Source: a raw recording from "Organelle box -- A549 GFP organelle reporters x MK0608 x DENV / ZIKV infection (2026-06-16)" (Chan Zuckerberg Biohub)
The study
Live A549 human lung adenocarcinoma cells carry one GFP organelle marker and one mCherry virus reporter, and are filmed with or without dengue or Zika virus, and with the replication inhibitor MK-0608 or its solvent DMSO.

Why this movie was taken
It is an uninfected, DMSO-only control for the Zika and drug wells. Top left: GFP-SEC61B (endoplasmic reticulum). Top right: label-free phase, one plane. Bottom left: mCherry pAL17, a ZIKV translocation sensor; from general knowledge, such sensors are anchored in the ER and move to the nucleus once viral protease cuts them. Bottom right: merge, GFP green, mCherry magenta. Spinning-disk confocal, 0.353 µm per pixel. Four frames, at 0, 6, 12 and 18 h after the first; cells can move, divide or detach unseen between them. GFP is a maximum projection that may not span the full cell depth. Fluorescence is shown at gamma 0.7 with fixed contrast; bright parts can saturate. Bleaching, drift and focus are uncorrected. Nobody chose this field for what it shows.

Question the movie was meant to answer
Without virus or drug, how do the ER marker, the sensor's distribution and the cells look over 18 h, and does anything change?

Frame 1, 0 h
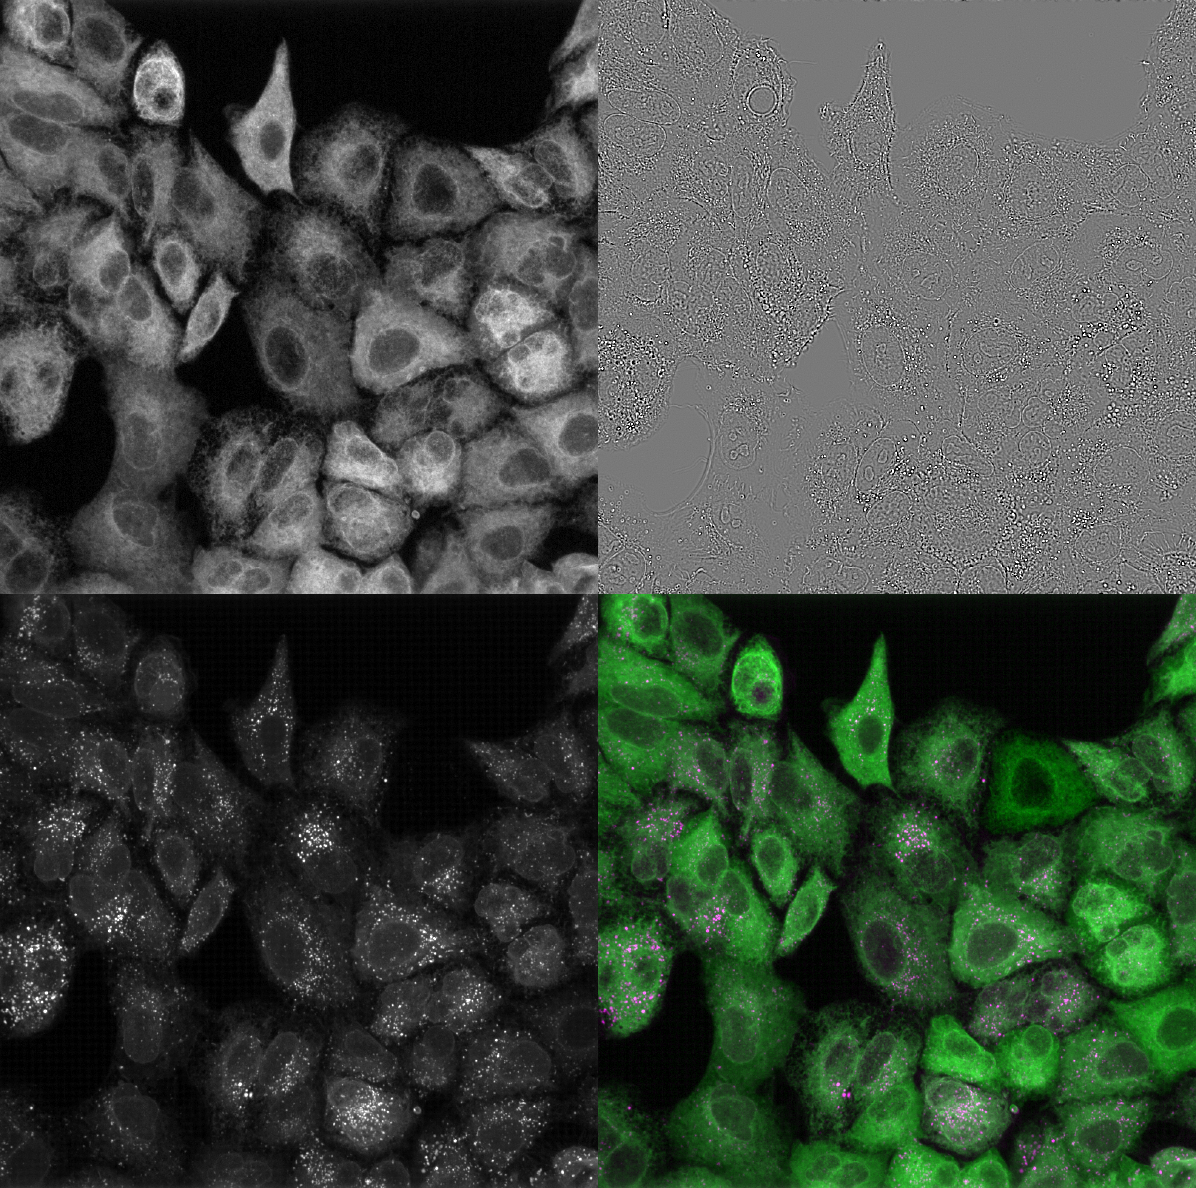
These A549 lung carcinoma cells form a patchy epithelial sheet with open, cell-free ground along its edges and two sizeable gaps within it. SEC61B is a subunit of the ER channel through which new secretory and membrane proteins enter, so GFP-SEC61B traces that membrane: it is continuous with the nuclear envelope, dense around the nucleus, and thins to a lacy network at the spread margins of several cells. The pAL17 sensor should be tethered to this same ER until Zika protease cuts it and its mCherry part moves into the nucleus. With neither virus nor drug here, the movie asks how stable that uncut state is over 18 h.

At the start, most nuclei are dimmer than their cytoplasm in the sensor channel, typically about three-quarters as bright, as expected without protease. A faint cytoplasmic and nuclear-rim signal fits ER-anchored sensor, but bright puncta, often clustered beside the nucleus, dominate in many cells and stand apart from SEC61B. They are probably lysosomes or autophagic bodies, where mCherry keeps its fluorescence [PMC3931630], though aggregates are possible. Expression is uneven: one cell at the sheet's edge carries GFP-SEC61B but almost no sensor, so its nucleus could not report cleavage. Nearby, a compact, rounded cell holds a round body about 10 µm across, sharply ringed in phase, poor in ER and nearly featureless inside. That favours a fluid-filled vacuole, though an engulfed cell is possible.

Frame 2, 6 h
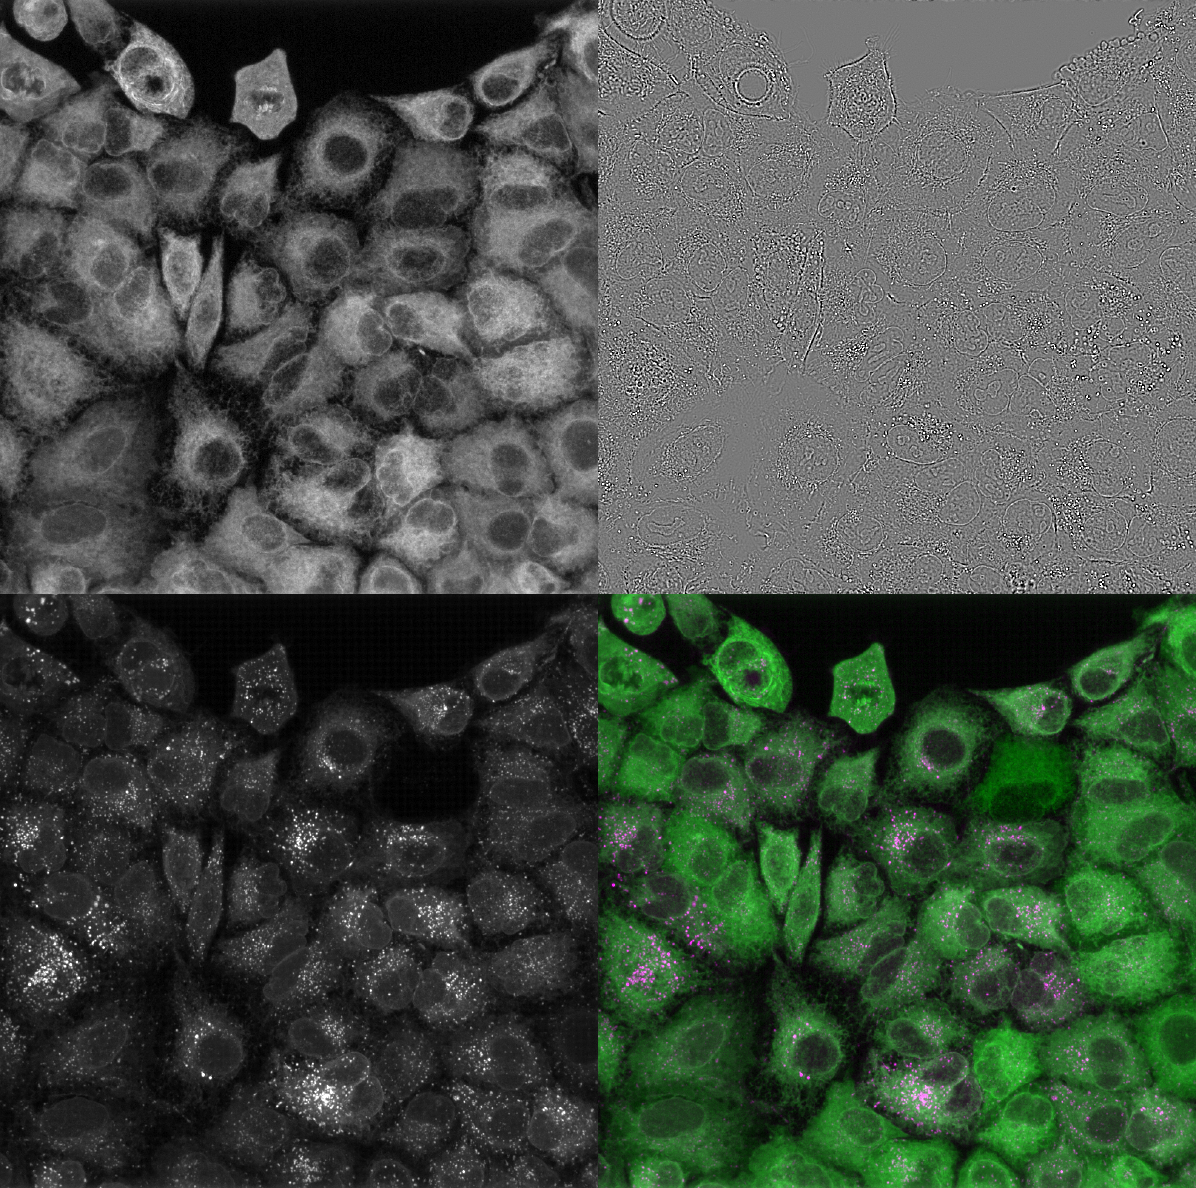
The sheet is both dividing and closing its gaps. Two cells look mitotic. The formerly spindle-shaped edge cell has probably become a compact, angular one that has lost its nuclear rim: a narrow central band is nearly free of both SEC61B and sensor, dense ER patches flank it and puncta are scattered through the cytoplasm. This fits condensed chromosomes lined up on a plate, because in other human cells ER is kept out of the spindle region and packed beyond it [PMC9066052]. At the side of the field, another cell shows a ragged central space empty of sensor, with ER reaching into it through a broken outline, as expected when the envelope opens early in mitosis. No DNA label confirms either stage.

The two large internal gaps are filled, and the open area beyond the sheet has shrunk by over a third, from about 5,500 to 3,400 µm². Two broad, thin cells that bordered one gap now lie across it, so migration and spreading did much of this. Elsewhere a compact pair rich in GFP-SEC61B has flattened and dimmed, as expected when the same ER covers more area.

The sensor still looks uncut: nuclei stay dimmer than the cytoplasm and puncta remain clustered beside many of them, a baseline feature without virus. The sensor-poor cell is still recognizable, so its low expression is stable. The cell with the ringed body has spread and elongated yet keeps the ring, now about 11 µm across, which argues against imminent death.

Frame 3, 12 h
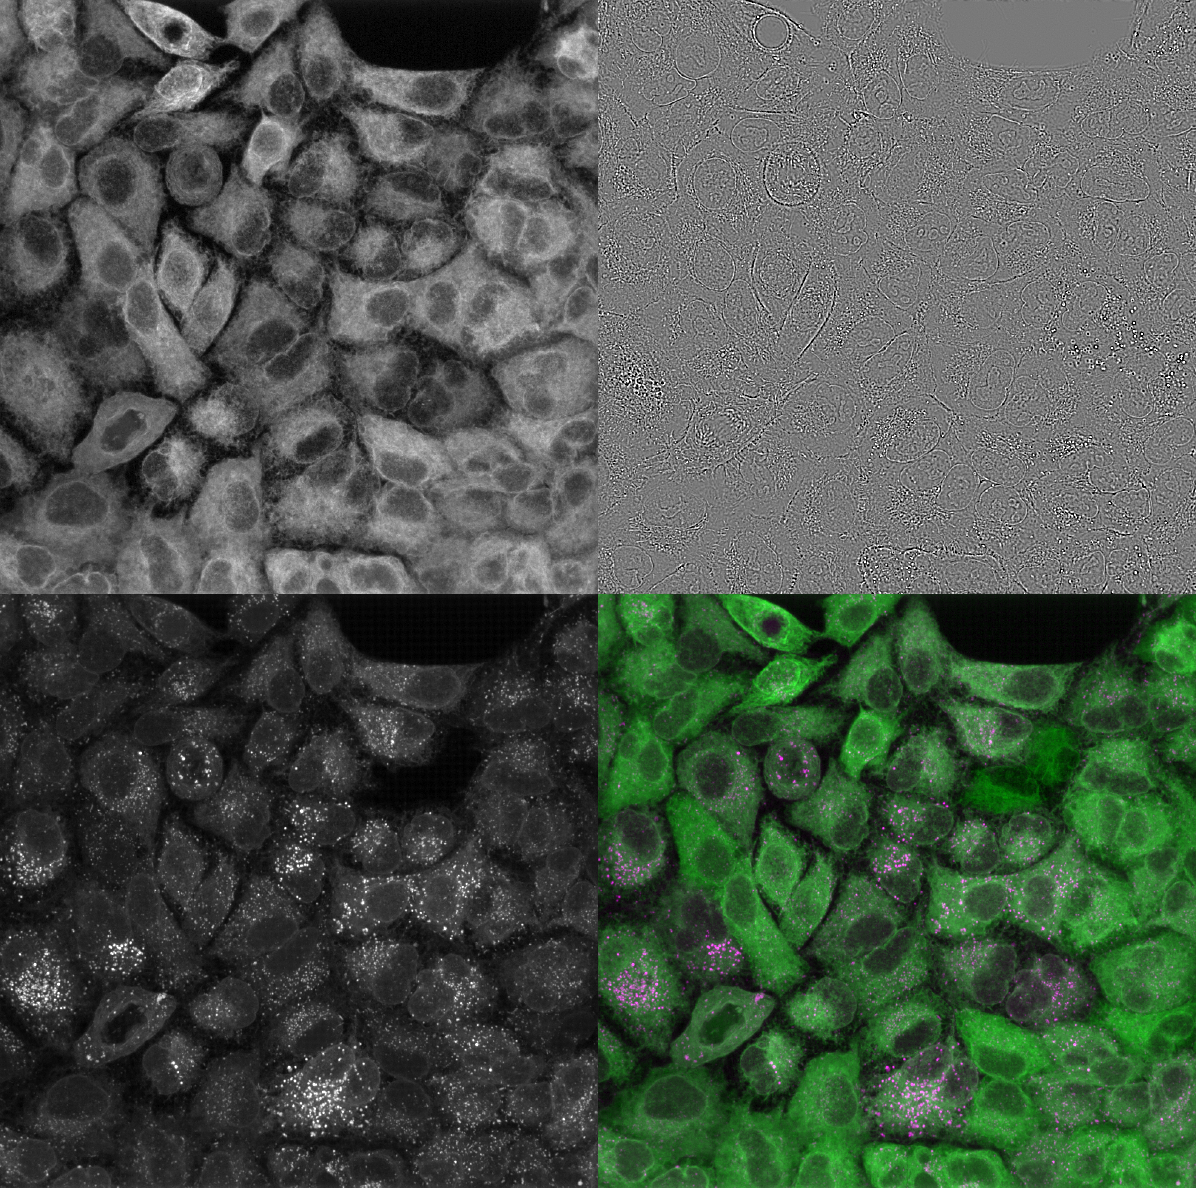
The sheet keeps dividing while it advances. The clearest product of division is at the sensor-poor cell: where one stood at 6 h, two smaller neighbours, each with its own nucleus, now share the same GFP-SEC61B-positive, nearly sensor-free state. They are very probably its daughters, since low expression acts as a natural lineage mark. Two other cells look mitotic. One has rounded up with a sharp phase outline, ER layered around its periphery, no distinct nuclear rim and scattered sensor puncta, though detachment is possible. The other, angular and still spread where the broad, thin cells lay, holds a sharp-edged central space with less sensor than neighbouring interphase nuclei and puncta pushed outward. That fits a spindle and chromosome region cleared of organelles.

Cells have moved into much of the open area that remained at 6 h, leaving a bay of about 1,260 µm² bordered by a broad, stretched cell. Proliferation adds cells, while migration and spreading probably carry them forward. The cell with the ringed body has narrowed but keeps the body, now about 12 µm across and still featureless inside, so it seems to be slowly enlarging, as a vacuole could.

Through this crowding, most interphase nuclei stay dimmer than their cytoplasm in the sensor channel, and puncta remain clustered in many cells. Growth, and divisions that probably opened the nuclear envelope, have therefore not produced a widespread cleavage-like signal.

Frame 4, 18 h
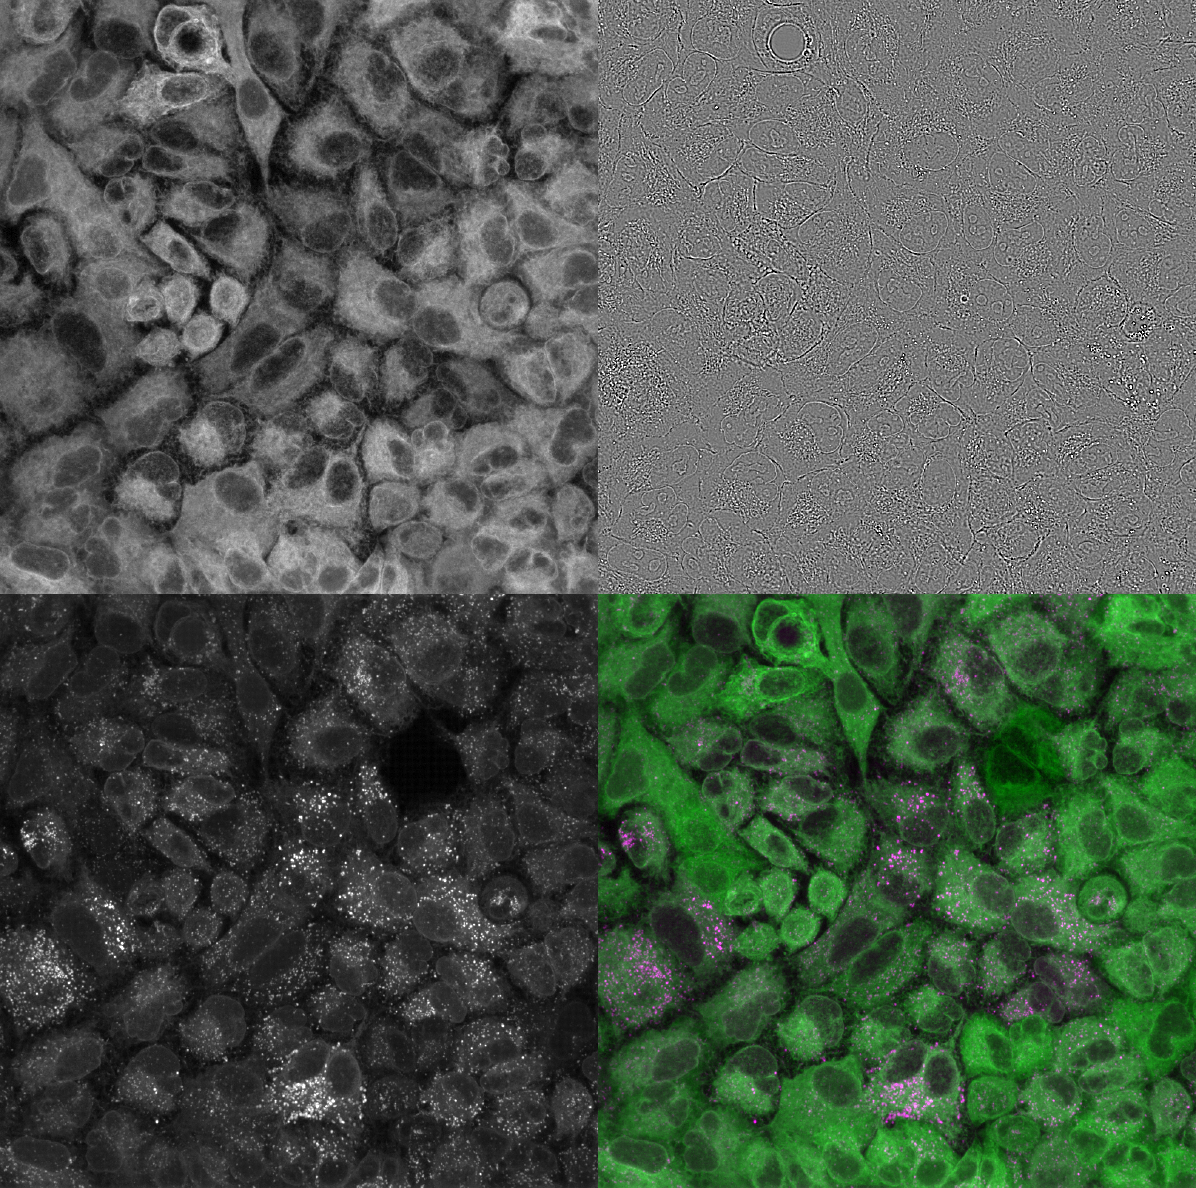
The sheet has become confluent: cells now cover the last open bay, so the only large dark patch left in the sensor channel is the sensor-poor pair. That pair still sits side by side with SEC61B in both cells and almost no sensor, supporting the sister-cell reading.

Neither mitosis-like cell from 12 h remains in that state; interphase cells occupy both places, as expected after division, although I cannot link them to it. Elsewhere another cell is now rounded and smooth-edged, with no clear nuclear rim, two small ER-poor spaces and central sensor puncta; mitosis or early death could both explain it. Where a slender pair lay, five small, compact, SEC61B-rich cells now cluster beside a slender one. One division of each member of the pair would give only four cells, so neighbours must have joined or the cells were not all their daughters. Crowding, contraction or early death could explain their small size. Several cells show lobed or clustered nuclear outlines, possibly from faulty segregation, so nuclear shape varies even without virus or drug.

The ringed-body cell has rounded again, its nucleus curved against the body, which is now about 13 µm across and probably indents it.

Most interphase nuclei remain dimmer than the cytoplasm in the sensor channel and puncta persist: over 18 h the sheet grew and rearranged without a widespread cleavage-like signal.

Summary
These A549 cells carry GFP-SEC61B in an ER membrane system continuous with the nuclear envelope, with the pAL17 sensor probably tethered to the same membrane. Uncut sensor should stay outside the nucleus. In every frame most nuclei were dimmer than the cytoplasm in the sensor channel, typically near three-quarters as bright, while many cells held bright puncta distinct from the ER pattern, probably in lysosomes or autophagic bodies. At 0 h the sheet was patchy. By 6 h cells had filled the two large internal gaps; the outer opening shrank from about 5,500 to 3,400 µm², to a 1,260 µm² bay at 12 h, and was gone by 18 h. Migration and spreading probably closed the gaps, with division adding cells: two probable mitoses were visible at 6 h and two more at 12 h, judged from lost nuclear rims and central zones cleared of sensor, and a sensor-poor cell at 6 h was replaced by two similar neighbours at 12 h. ER spread thinly in flattened cells and stayed concentrated in compact ones, while the sensor's overall pattern held.

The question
The movie answers partly. All four frames show a continuous ER with visible nuclear rims in most cells, mostly sensor-dim nuclei and persistent puncta, so growth without virus or drug did not produce widespread nuclear sensor. What changed was the tissue: it became crowded and confluent, with divisions, local rounding and a cluster of small SEC61B-rich cells at 18 h. Neither compact, bright ER nor puncta alone should therefore be read as infection. This field alone cannot show that the sensor works, but in two Zika-infected, drug-free fields of the same experiment sensor fills many nuclei by 12 h, a change absent here. Small intensity changes cannot be judged, because bleaching and focus are uncorrected, and six-hour gaps could hide brief events.

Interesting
1. One cell keeps a ringed, ER-poor body from 0 to 18 h while changing shape, and the body appears to enlarge from about 10 to 13 µm, though focus could contribute. Its phase interior is almost featureless, favouring a fluid-filled vacuole over an engulfed cell. From 6 h, SEC61B falls inside it to roughly a tenth of the surrounding level while sensor-channel signal stays at three-quarters or more, so overlying ER alone explains that signal poorly; mCherry or autofluorescence in the lumen is possible. Confidence is high for persistence, moderate for growth and vacuole. Membrane, LAMP1 and dextran labels with z-stacks would test this.

2. A few cells, including one at the sheet's side and one lower in the field, look puncta-rich in every frame. They may have higher sensor expression or slower lysosomal clearance. Confidence is moderate for persistence, low for cause. LysoTracker, bafilomycin and single-cell tracking would help.

3. Lobed or clustered nuclear outlines are present in all four frames, before confluence as well as after, so crowding alone cannot explain them. Faulty segregation or multinucleation is possible; overlap in projection could mimic either. Confidence is moderate for shape, low for cause. DNA and lamin labels with frequent imaging would distinguish them.

